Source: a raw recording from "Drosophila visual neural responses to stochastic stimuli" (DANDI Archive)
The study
The authors image neurons of the motion-detection circuit in the optic lobe of living fruit flies by two-photon microscopy while the flies view visual stimuli. T4 (light edges) and T5 (dark edges) are direction-selective cells that compare signals from neighbouring points in space. Ion channel expression is altered in single cell types to ask how the timing of inputs bears on the speed tuning of motion detection.

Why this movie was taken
It is one recording of many, from a female labelled T4T5_GC6f_Mi1, apparently a genetic control with the Mi1 driver and no manipulation. T4 and T5 express GCaMP6f, which brightens as calcium rises. Left panel: fluorescence at one fixed contrast. Right panel: dF/F against each pixel's 25th percentile in this clip, from -43.5% (black) to +494.7% (white), dim pixels damped. The clip covers 0 to 59.69 s, the first 780 of 12762 raw frames, 4 averaged per frame (about 0.31 s each, assuming 13 Hz; the series header says 3 Hz). Stimulus identity and times are not stored; scale is not recorded. Frames appear already motion-corrected, so black margins and jumps can occur; two strongly shifted raw frames were moved back. Horizontal stripes or uniform background flicker are probably stray stimulus light. The picture may be rotated or mirrored.

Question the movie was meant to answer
Does calcium in T4 and T5 change during a visual-stimulus session in this control fly, and if so, where and when?

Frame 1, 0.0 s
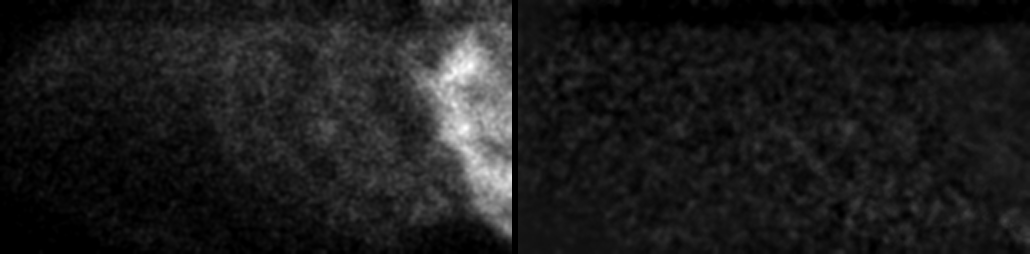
T4 and T5 neurons are near their low-calcium baseline as the clip opens. In other work, T4 dendrites collect input in medulla layer 10 and T5 dendrites in the first lobula layer. Each cell compares signals from neighbouring points in visual space, T4 for light edges and T5 for dark edges. Their axons then run to the lobula plate, where four layers sort them by preferred direction. Motion in a cell's preferred direction depolarises it, voltage-gated channels admit calcium, and GCaMP6f brightens. Mi1, the driver line here, is a cholinergic input that carries light increments to T4; with no manipulation, its signalling should be normal, so this fly shows the unaltered response.

The broad, dim, textured tissue is probably neuropil holding T4/T5 processes, perhaps the lobula plate, though this frame shows no layers that would settle it. The much brighter tissue along one edge could be densely labelled processes or cell bodies, or autofluorescence; its brightness alone does not mean high calcium, because its dF/F is as flat as elsewhere. Across the neuropil, including the close-up, dF/F shows only weak, grainy variation, consistent with photon noise on resting GCaMP6f. No localised response is visible yet, and whether a stimulus is on is unknown.

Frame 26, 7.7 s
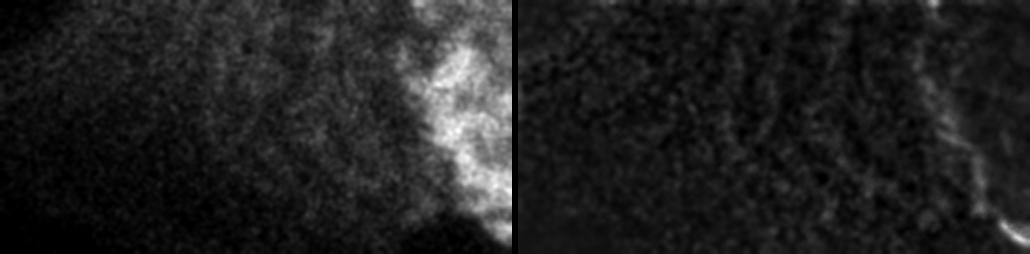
T4 and T5 still show no clear calcium response; the brain has probably shifted slightly under the microscope. The strongest dF/F increase is a thin rim along the border of the bright tissue. It appears by 1.2 s, largely vanishes at 2.5 s and is back by 3.7 s, while the tissue inside stays nearly flat. Calcium entry should brighten whole dendrites or axon terminals, whereas bright tissue sliding over a dark border produces just such a rim. The fly's own movements or pulsation of the brain could cause this.

Faint curved, roughly parallel bands now show in the dim neuropil. They hint at layers, as expected if T4/T5 terminals in the lobula plate lie here, but they come and go with the rim, so they probably mark displaced structure more than activity. The bright tissue contains darker gaps, possibly unlabelled profiles or nuclei that exclude GCaMP6f, which would favour cell bodies without proving it.

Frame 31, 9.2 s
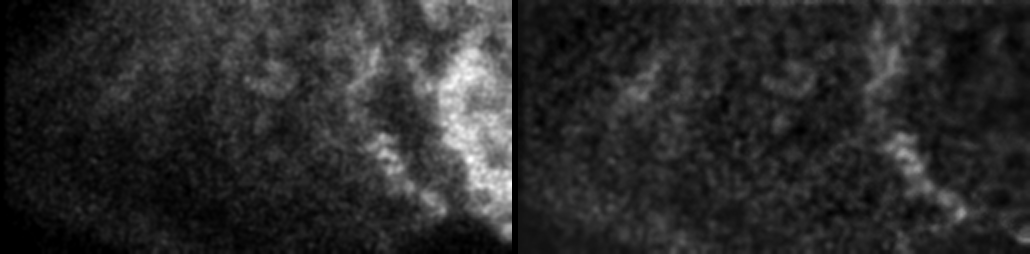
A subset of T4/T5 processes has probably begun to respond: this is the first dF/F change that sample shift alone explains poorly. A visual trigger is likely, because from 8.3 s the background also climbs outside the labelled tissue, probably stray light from a display that is getting brighter, while the neuropil as a whole brightens weakly. Faint patches brighten in the middle and far neuropil from 8.3 to 8.6 s. By 8.9 s a clumpy strip brightens near the bright tissue, separated from it by a dark gap, and by 9.2 s its raw fluorescence has roughly doubled. A rise over several tenths of a second fits calcium entering through voltage-gated channels and binding GCaMP6f.

The strip's clumps could be groups of axon terminals or dendrites. Its confinement suggests that cells sharing a layer are recruited together, as expected if they share a preferred direction, but the frames do not identify the layer or T4 versus T5. The border rim fades as the brain shifts at 9.2 s, so a focus shift bringing labelled processes into view remains possible; fading in place would favour calcium. The bright tissue's interior still shows no clear response.

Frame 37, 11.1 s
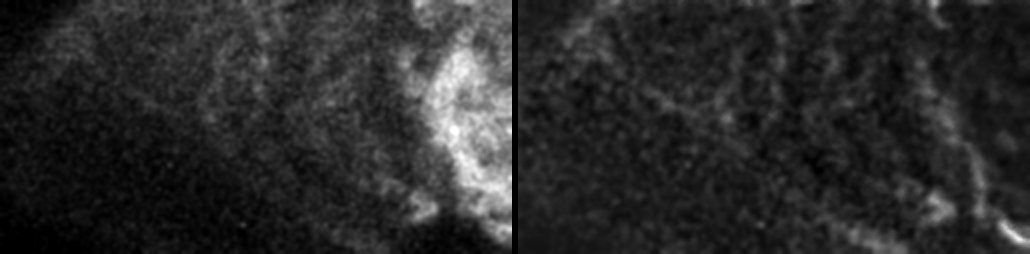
The T4/T5 processes in the strip have probably finished a brief calcium transient. The strip is still bright at 9.5 s, dims at 9.8 s and is nearly gone by 10.2 s, fading in place rather than sliding away. That favours calcium, with channels closing, calcium being pumped out or buffered and GCaMP6f releasing what it had bound. A decay over several tenths of a second is plausible for this indicator. The bright tissue changes texture over the same frames, however, so some focus drift may contribute. A small spot in the middle neuropil, visible at 9.5 to 9.8 s, also fades, perhaps one process responding briefly.

By 10.8 s most of the neuropil is back near baseline. At 11.1 s two new places brighten, a compact patch near the strip's former lower end and a clump along the lower tissue margin, probably different groups of T4/T5 processes. The border rim and faint bands return at the same moment, as the bright tissue shifts toward the neuropil, so movement adds to the picture, but the margin clump remains after the shift is subtracted, which favours calcium there.

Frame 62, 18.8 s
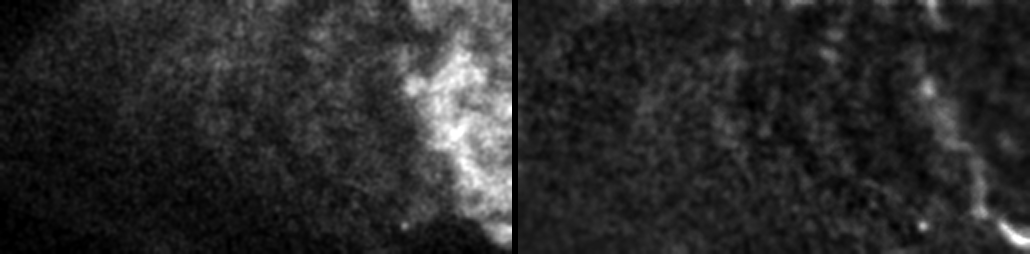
T4/T5 processes have been activated in sequence, and the last group then stayed active for several seconds. From 11.1 to 11.7 s calcium rises in clumps along the lower tissue margin. The peak then moves away from the bright tissue and up into the middle neuropil, reaching it at 12.3 s and ending in a compact patch at 12.9 s, in raw fluorescence as well as dF/F. It covers about a third of the field's width in 1.8 s, while the bright tissue shifts by far less, so displacement cannot carry it. The compact patch at 12.9 to 13.5 s is therefore the end of a continuous path rather than an unrelated group. Neighbouring T4/T5 cells view neighbouring points in space, so an edge crossing the visual field could recruit them in this order.

A second spot flickers nearer the bright tissue at 12.6 s, and the whole neuropil brightens broadly until about 13.8 s. The patch at the end of the path fades in place and is barely visible by 17.5 s. That is slow for GCaMP6f alone, suggesting lingering calcium or continued weak input, although slow focus drift could contribute.

The rim is back by 13.5 s and remains at 18.8 s, consistent with lasting displacement, while most neuropil is near baseline.

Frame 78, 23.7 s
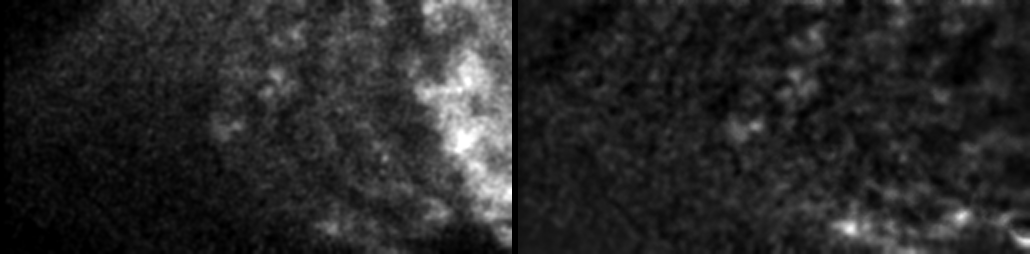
Several small groups of T4/T5 processes in the middle neuropil are active in overlapping episodes. By 19.1 s two patches brighten, one where the earlier path ended and one nearer the bright tissue. The nearer one peaks at 19.4 s and fades slowly, while the first peaks at 20.0 to 20.3 s, in raw fluorescence too, so their calcium is not controlled by one shared signal. A third patch appears between them at 21.8 s as the first dims, and the first recovers at 22.5 s, which may be renewed input. The bright tissue moves little from 19.1 to 21.5 s, so displacement explains these rises poorly. This order does not suggest a simple sweep across retinotopic space.

At 23.1 s calcium begins to rise along the lower tissue margin, and by 23.4 to 23.7 s a clumpy strip there is bright. The rim vanishes and the bright tissue shifts as this happens, but the strip starts before the shift and survives correcting for it, so calcium is the better explanation.

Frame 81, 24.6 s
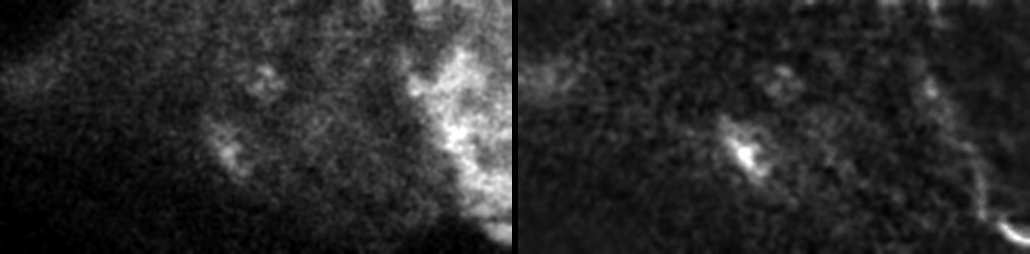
T4/T5 processes are again activated in sequence along the lower side of the neuropil, repeating the path seen from 11 to 13 s. The strip near the lower tissue margin fades by 24.0 s as a patch rises farther from the bright tissue. At 24.3 s the activity lies farther along, and by 24.6 s it is a strong, elongated patch in the middle neuropil, bright in raw fluorescence too. The bright tissue shifts far less, so sideways displacement cannot carry the patch that far. The route and direction are the same as 12 s earlier, so the same cells have probably been recruited in the same order.

Neighbouring T4/T5 cells view neighbouring points in space, so a moving edge could recruit them this way, and the match suggests a second edge moving in the same direction. The two passes may differ in contrast: background light outside the tissue was rising around the first and is falling now, which would suit a light edge and then a dark edge, driving T4 and T5 in turn, though this is a guess. The upper patch persists throughout, so the sequence does not include every active process.

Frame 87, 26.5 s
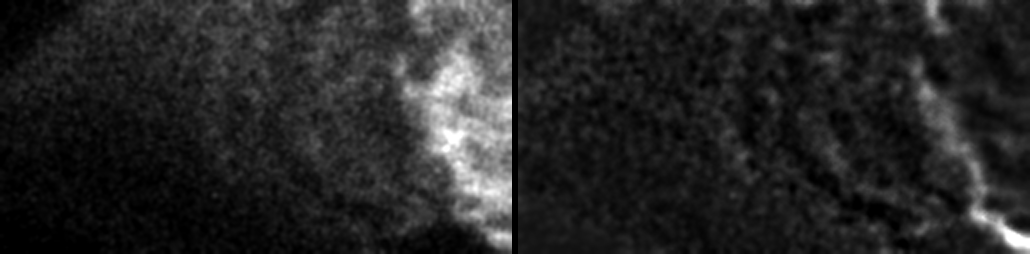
The T4/T5 processes in the middle neuropil have mostly cleared their calcium, ending this burst of activity. The elongated patch is still strong at 24.9 s, though more compact, breaks into weaker clumps at 25.2 s and leaves only a faint trace near the same site from 25.5 to 26.2 s. A fall over roughly a second, with a weak tail, suits calcium extrusion and GCaMP6f unbinding. Most of it precedes the rim's strong return at 25.8 s, which favours calcium, although the changing shape leaves room for some focus shift.

The upper patch has almost gone by 24.9 s, while tissue at the far edge of the neuropil peaks and then fades. This could be a late group of processes, but a gap separates it from the main patch, so it does not show that the sweep continued. Another small group near the bright tissue brightens at 25.2 s and fades by 25.8 s, possibly a brief separate response.

By 26.5 s most neuropil is near baseline, and the remaining rim and curved bands probably reflect displacement.

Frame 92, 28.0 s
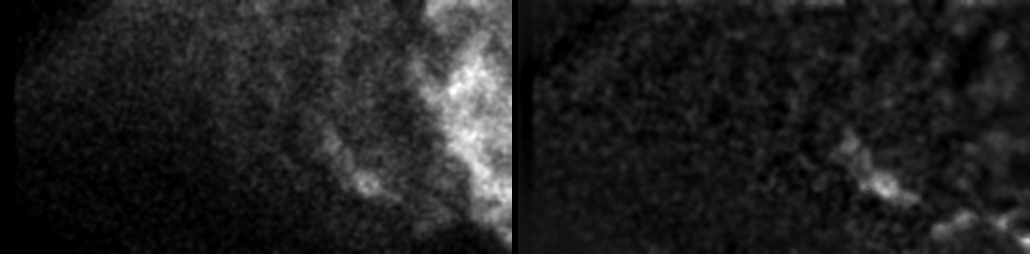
A curved strip of T4/T5 processes in the neuropil has probably entered a new, sustained calcium rise. It lies on the side toward the bright tissue, but farther from it than the strip that flashed at 9 s, so a different set of processes is active. The strip is faint at 26.8 s, clearer at 27.1 s and strongest toward its lower end from 27.4 s, in raw fluorescence as well as dF/F. The border rim stays nearly unchanged until 27.4 s, so displacement explains this onset poorly. A build-up over most of a second suggests continued input or groups joining in turn, although no clear sweep is visible. The rest of the neuropil is quiet and the background light has fallen back to its opening level, so the display has probably dimmed.

The strip follows the course of the faint curved bands, so those bands probably include real layers, and neighbouring cells within one appear to be recruited together. Which layer, and whether T4 or T5, remains unknown.

By 28.0 s the rim has vanished as the tissue shifts back, yet the strip persists as clumps, perhaps separate terminals or dendrites. The new spots near the lower tissue margin and the weak patches inside the bright tissue appear with that shift, so they may be movement.

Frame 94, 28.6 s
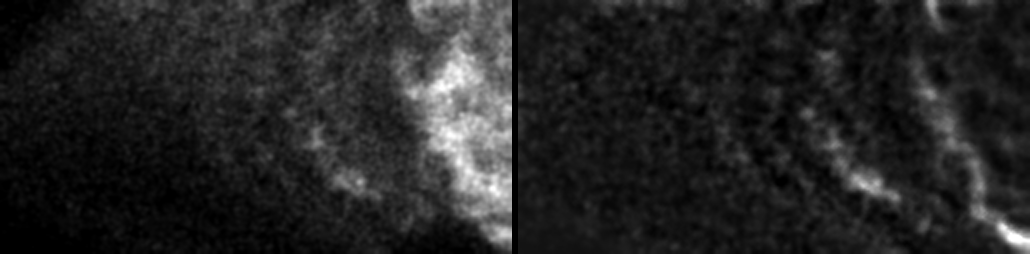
The T4/T5 processes in the curved strip are still holding raised calcium, now nearly 2 s after it began to climb. Between 28.0 and 28.3 s the bright tissue slides back toward the neuropil and the border rim returns. The strip moves with it by a similar distance and stays bright in raw fluorescence, so it is a labelled structure carried with the brain. Keeping its signal through both shifts argues against a brief focus artefact. GCaMP6f would normally dim well within this time, so calcium entry is probably continuing, perhaps from prolonged or repeated visual input.

By 28.6 s small, weak spots appear beyond the strip's upper end, roughly along the same curve, while the tissue barely moves. More processes in that layer may be joining, but they are near the noise and do not establish a sweep.

The spots near the lower margin and the patches inside the bright tissue largely disappear with the shift, supporting the movement explanation.

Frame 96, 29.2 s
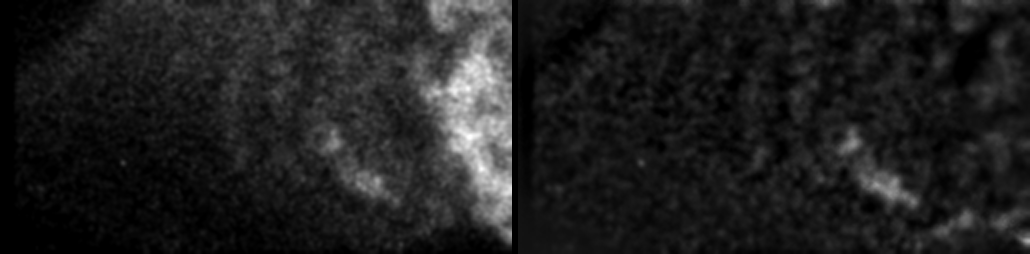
The T4/T5 processes in the curved strip still hold raised calcium, about 2.4 s after the rise began, so their input is probably continuing or repeating. The brain shifts again, carrying the strip's two main clumps and the bright tissue by about the same distance, and both clumps remain bright in raw fluorescence at 29.2 s. The softer, dimmer strip at 28.9 s is probably smeared by that movement rather than reflecting a brief calcium fall, because the bright tissue blurs too.

The strip's thin upper end has faded by 29.2 s, leaving the signal concentrated in the clumps. Those processes may be clearing calcium first, but a focus change could do the same. The small spots beyond that end do not persist, so my suggestion that more processes were joining now looks weak.

The rim's loss, and the weak patches returning inside the bright tissue and along the lower margin, repeat the pattern at 28.0 s, again pointing to displacement.

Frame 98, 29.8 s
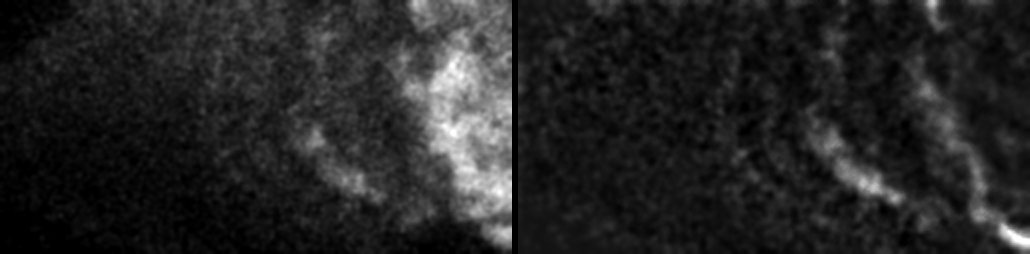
The T4/T5 processes in the curved strip still hold raised calcium about 3 s after the rise began, with no clear decay, so excitatory input is probably continuing or being renewed. The brain slides back toward the bright tissue's neuropil side by 29.5 s. Both main clumps travel with it by a similar distance and remain distinct in raw fluorescence at 29.8 s. The weaker upper clump at 29.5 s is probably motion blur, since the bright tissue softens in the same frame.

By 29.8 s the clumps are joined again and the strip's thin upper end is back, so its loss at 29.2 s was more likely displacement or focus than calcium clearing first. A faint patch farther up the same curve appears only at 29.8 s. It may be more processes in that layer, but similar spots appeared at 28.6 s after the same kind of shift, so position could explain it.

The broad, strong rim fits labelled tissue moving over a darker gap, not new calcium entry.

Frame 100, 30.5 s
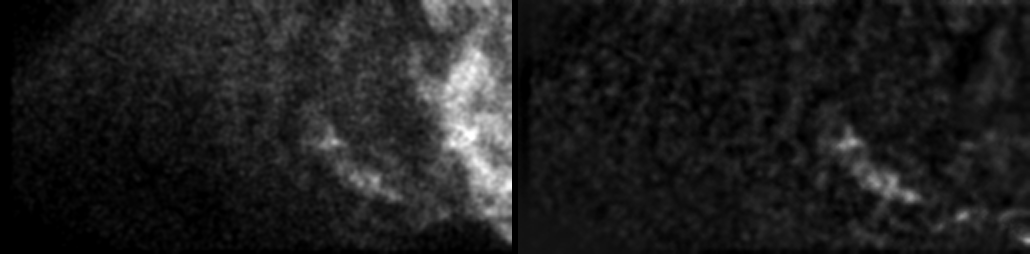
The T4/T5 processes in the curved strip still hold raised calcium, about 3.7 s after the rise began, although the strip looks slightly narrower and weaker in dF/F than at 29.8 s. The brain slides again, and the strip's two clumps and the bright tissue move together by a similar distance. At 30.2 s all of them are smeared, so the doubled look of the upper clump is motion rather than new processes joining. By 30.5 s both clumps are sharp again in raw fluorescence, so excitatory input is probably continuing or recurring. The modest weakening could be the start of calcium clearance, but the shift compares the strip with different baseline pixels, so it is not yet a decay.

The faint patch farther up the curve loses its dF/F signal with this shift, so displacement now explains it better than recruitment. The rim's loss and the spots along the lower margin again follow the movement, and the rest of the neuropil stays near baseline.

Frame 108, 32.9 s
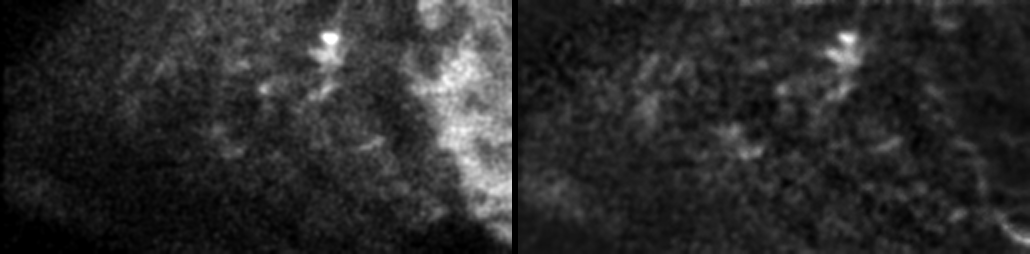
The T4/T5 processes in the curved strip have probably cleared most of their calcium, and other groups are now activated. The strip weakens from 30.8 to 31.7 s while the bright tissue moves little, so this looks like real decay as input wanes. Its lower part recovers slightly at 32.0 s, then it is almost gone by 32.6 s, ending a response of over 5 s.

At 32.0 s fine streaks brighten in the far neuropil, and by 32.6 s the signal is stronger in a patch farther down the same course. A new clump also appears nearer the bright tissue, above the former strip. By 32.9 s that clump is intense and branching in raw fluorescence, joined by several smaller patches, as the far patch weakens. Such scattered recruitment suggests a change in visual input reaching several retinotopic positions or layers, but the stimulus is unknown. The rim's return at 32.9 s reveals some displacement, so a focus change may contribute to the smaller patches; the main clump rose before it.

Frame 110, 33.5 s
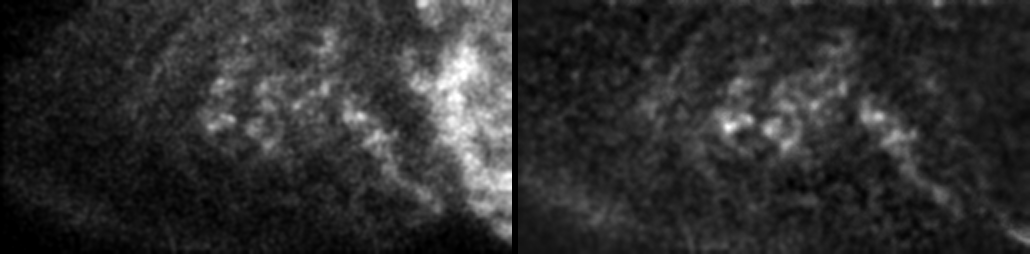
T4/T5 processes are now active in the widest pattern so far, as excitation moves from one group to others. The intense upper clump weakens by 33.2 s and is only a faint trace by 33.5 s. Meanwhile, an arc of small patches brightens below it in the middle neuropil, and by 33.5 s the strongest signal lies in still lower patches, one of them ring-like, perhaps terminals around an unlabelled profile. The bright tissue moves far less than this spread, so successive calcium entry is more likely than displacement, and a stimulus crossing neighbouring retinotopic positions could produce it. Background light outside the tissue is climbing again, as it did at 8 to 9 s, so the display is probably brightening.

A clumpy strip next to the bright tissue also rises at 33.2 s and strengthens at its upper end by 33.5 s. It lies where the 9 s strip lay, not where the sustained strip was; that one stays near baseline. So two parallel bands of processes answer at different phases of the stimulus, as separate layers would. The clump's quick fall and the rim's weakening at 33.5 s leave room for some focus change.

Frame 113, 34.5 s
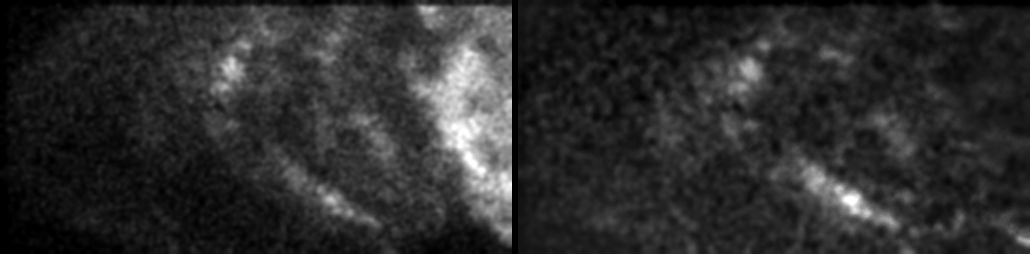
T4/T5 processes are now handing activity along a continuous curved band, the clearest travelling pattern so far. At 33.8 s a compact patch flares just below the ring-like one. By 34.2 s activity has stretched toward the lower tissue margin, and by 34.5 s its peak lies farther along while the starting end dims. The bright tissue shifts only slightly, so successive calcium entry explains this better than displacement. Neighbouring retinotopic positions being stimulated in turn could produce it.

This sequence runs opposite to those at 12 and 24 s, and in a different band: with the brain's shifts removed, it lies about a tenth of the field's width nearer the bright tissue and runs parallel to theirs. In other work, T4/T5 axons with different preferred directions end in separate parallel lobula plate layers (PMC5582866), so these may be two such layers with opposite preferences, crossed by edges moving in opposite directions.

On the far side of the neuropil, activity moves the other way: the lower patch fades as one above it brightens by 34.2 s, roughly continuing the line of the earlier band. An edge crossing curved layers could give this divergence.

The strip next to the bright tissue loses its lower tail by 33.8 s, then fades.

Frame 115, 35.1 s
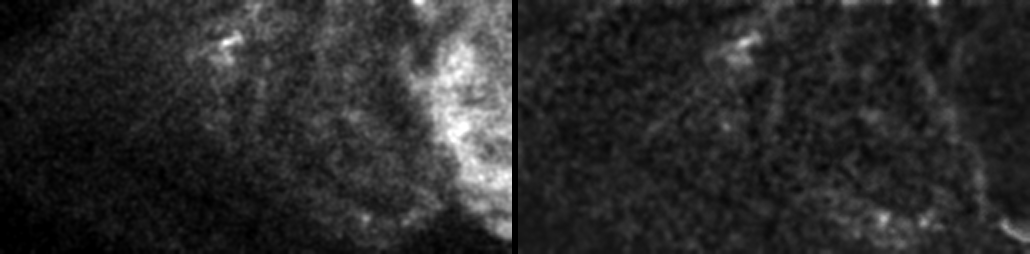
The T4/T5 processes along the curved band are completing their handoff, as excitation reaches the lower margin and the cells behind clear their calcium. By 34.8 s the starting half of the band is almost dark and the peak is a compact spot farther toward the bright tissue. By 35.1 s that spot is weaker, with little further advance, and faint clumps continue the curve beyond it. The wave may be running out there, or the band may leave the focal plane. Each site falls within about 0.3 to 0.6 s, as expected if input at each position is brief and calcium is promptly cleared.

On the far side, activity keeps spreading the other way: a second clump brightens above the first by 34.8 s and becomes a fine, branching process by 35.1 s, perhaps a dendrite or terminal arbor. The two ends are still separating, which supports the diverging pattern. The strip next to the bright tissue is nearly back to baseline. The rim's return at 35.1 s marks displacement, so that frame's finer shapes and part of its dimming may reflect focus.

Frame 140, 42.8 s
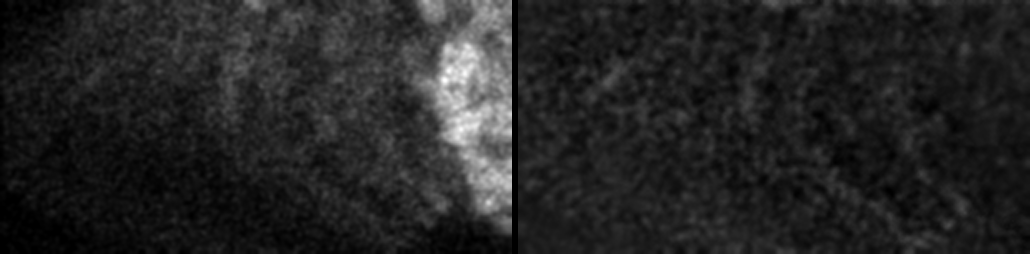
T4/T5 processes have finished the wide burst and, after a weaker second rise, returned to near-resting calcium. By 36.3 s the lower-margin band is dark, so the wave was not sustained there. The fine branching process on the far side has also faded, while signal at the upper edge of the field suggests that the opposite spread may be leaving view. A three-spot clump brightens briefly on the far side, near where the earlier upward path ended, probably another local group of processes.

From 36.6 to 37.5 s the far and upper neuropil brighten again, in patches near the upper edge and more broadly. Background light outside the tissue rises at the same time, so part of this is probably stray light and part weak, widespread input.

From 38.8 s the neuropil is nearly flat, apart from faint patches at 39.7, 41.5 and 42.2 s that are close to noise. The background stays above its opening level, so the display is probably still bright. In other work T4 and T5 respond selectively to moving brightness changes (PMC5582866), so steady light without motion would leave them quiet like this. The rim's loss marks another shift, but the earlier strip survived such shifts, so displacement alone is unlikely to explain the quiet.

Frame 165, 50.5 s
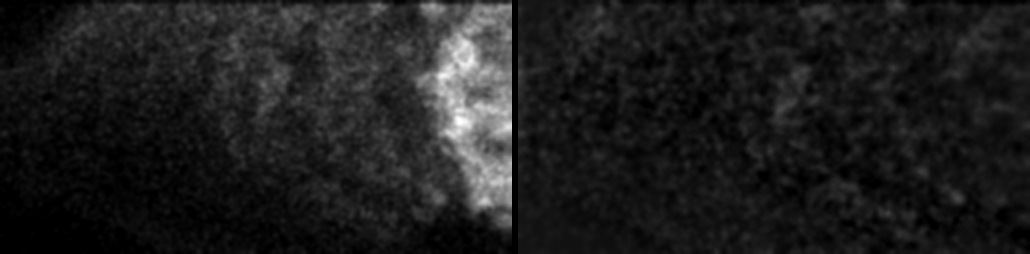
T4/T5 processes respond again after the quiet spell, and activity again travels along the curved band toward the lower margin. The neuropil is still near baseline at 44.0 s. At 44.6 s a clump rises in the far half of the neuropil, at 44.9 s another appears nearer the bright tissue, and by 45.2 s clumps stand in a row that cuts across the curved bands, in raw fluorescence too. Processes in several layers are therefore probably active at once, at neighbouring positions.

From 45.5 s the strongest signal lies in the band that carried the 34 s sequence. Its peak moves downward to 46.2 s and reaches the lower margin by about 47 s, in the same direction as at 34 s. A weaker patch next to the bright tissue descends in parallel from 45.8 to 46.8 s. The bright tissue moves far less than either, so successive calcium entry is likely, and an edge crossing retinotopic positions would explain both. Background light was rising around the 34 s sequence and is falling here, so the two may be a light edge and then a dark edge moving the same way, though this is a guess.

A spot in the middle of the band stays bright at 47.1 to 47.7 s, weakens by 48.0 s and fades by 49.2 s. By 50.5 s calcium is near rest and the background has dropped.

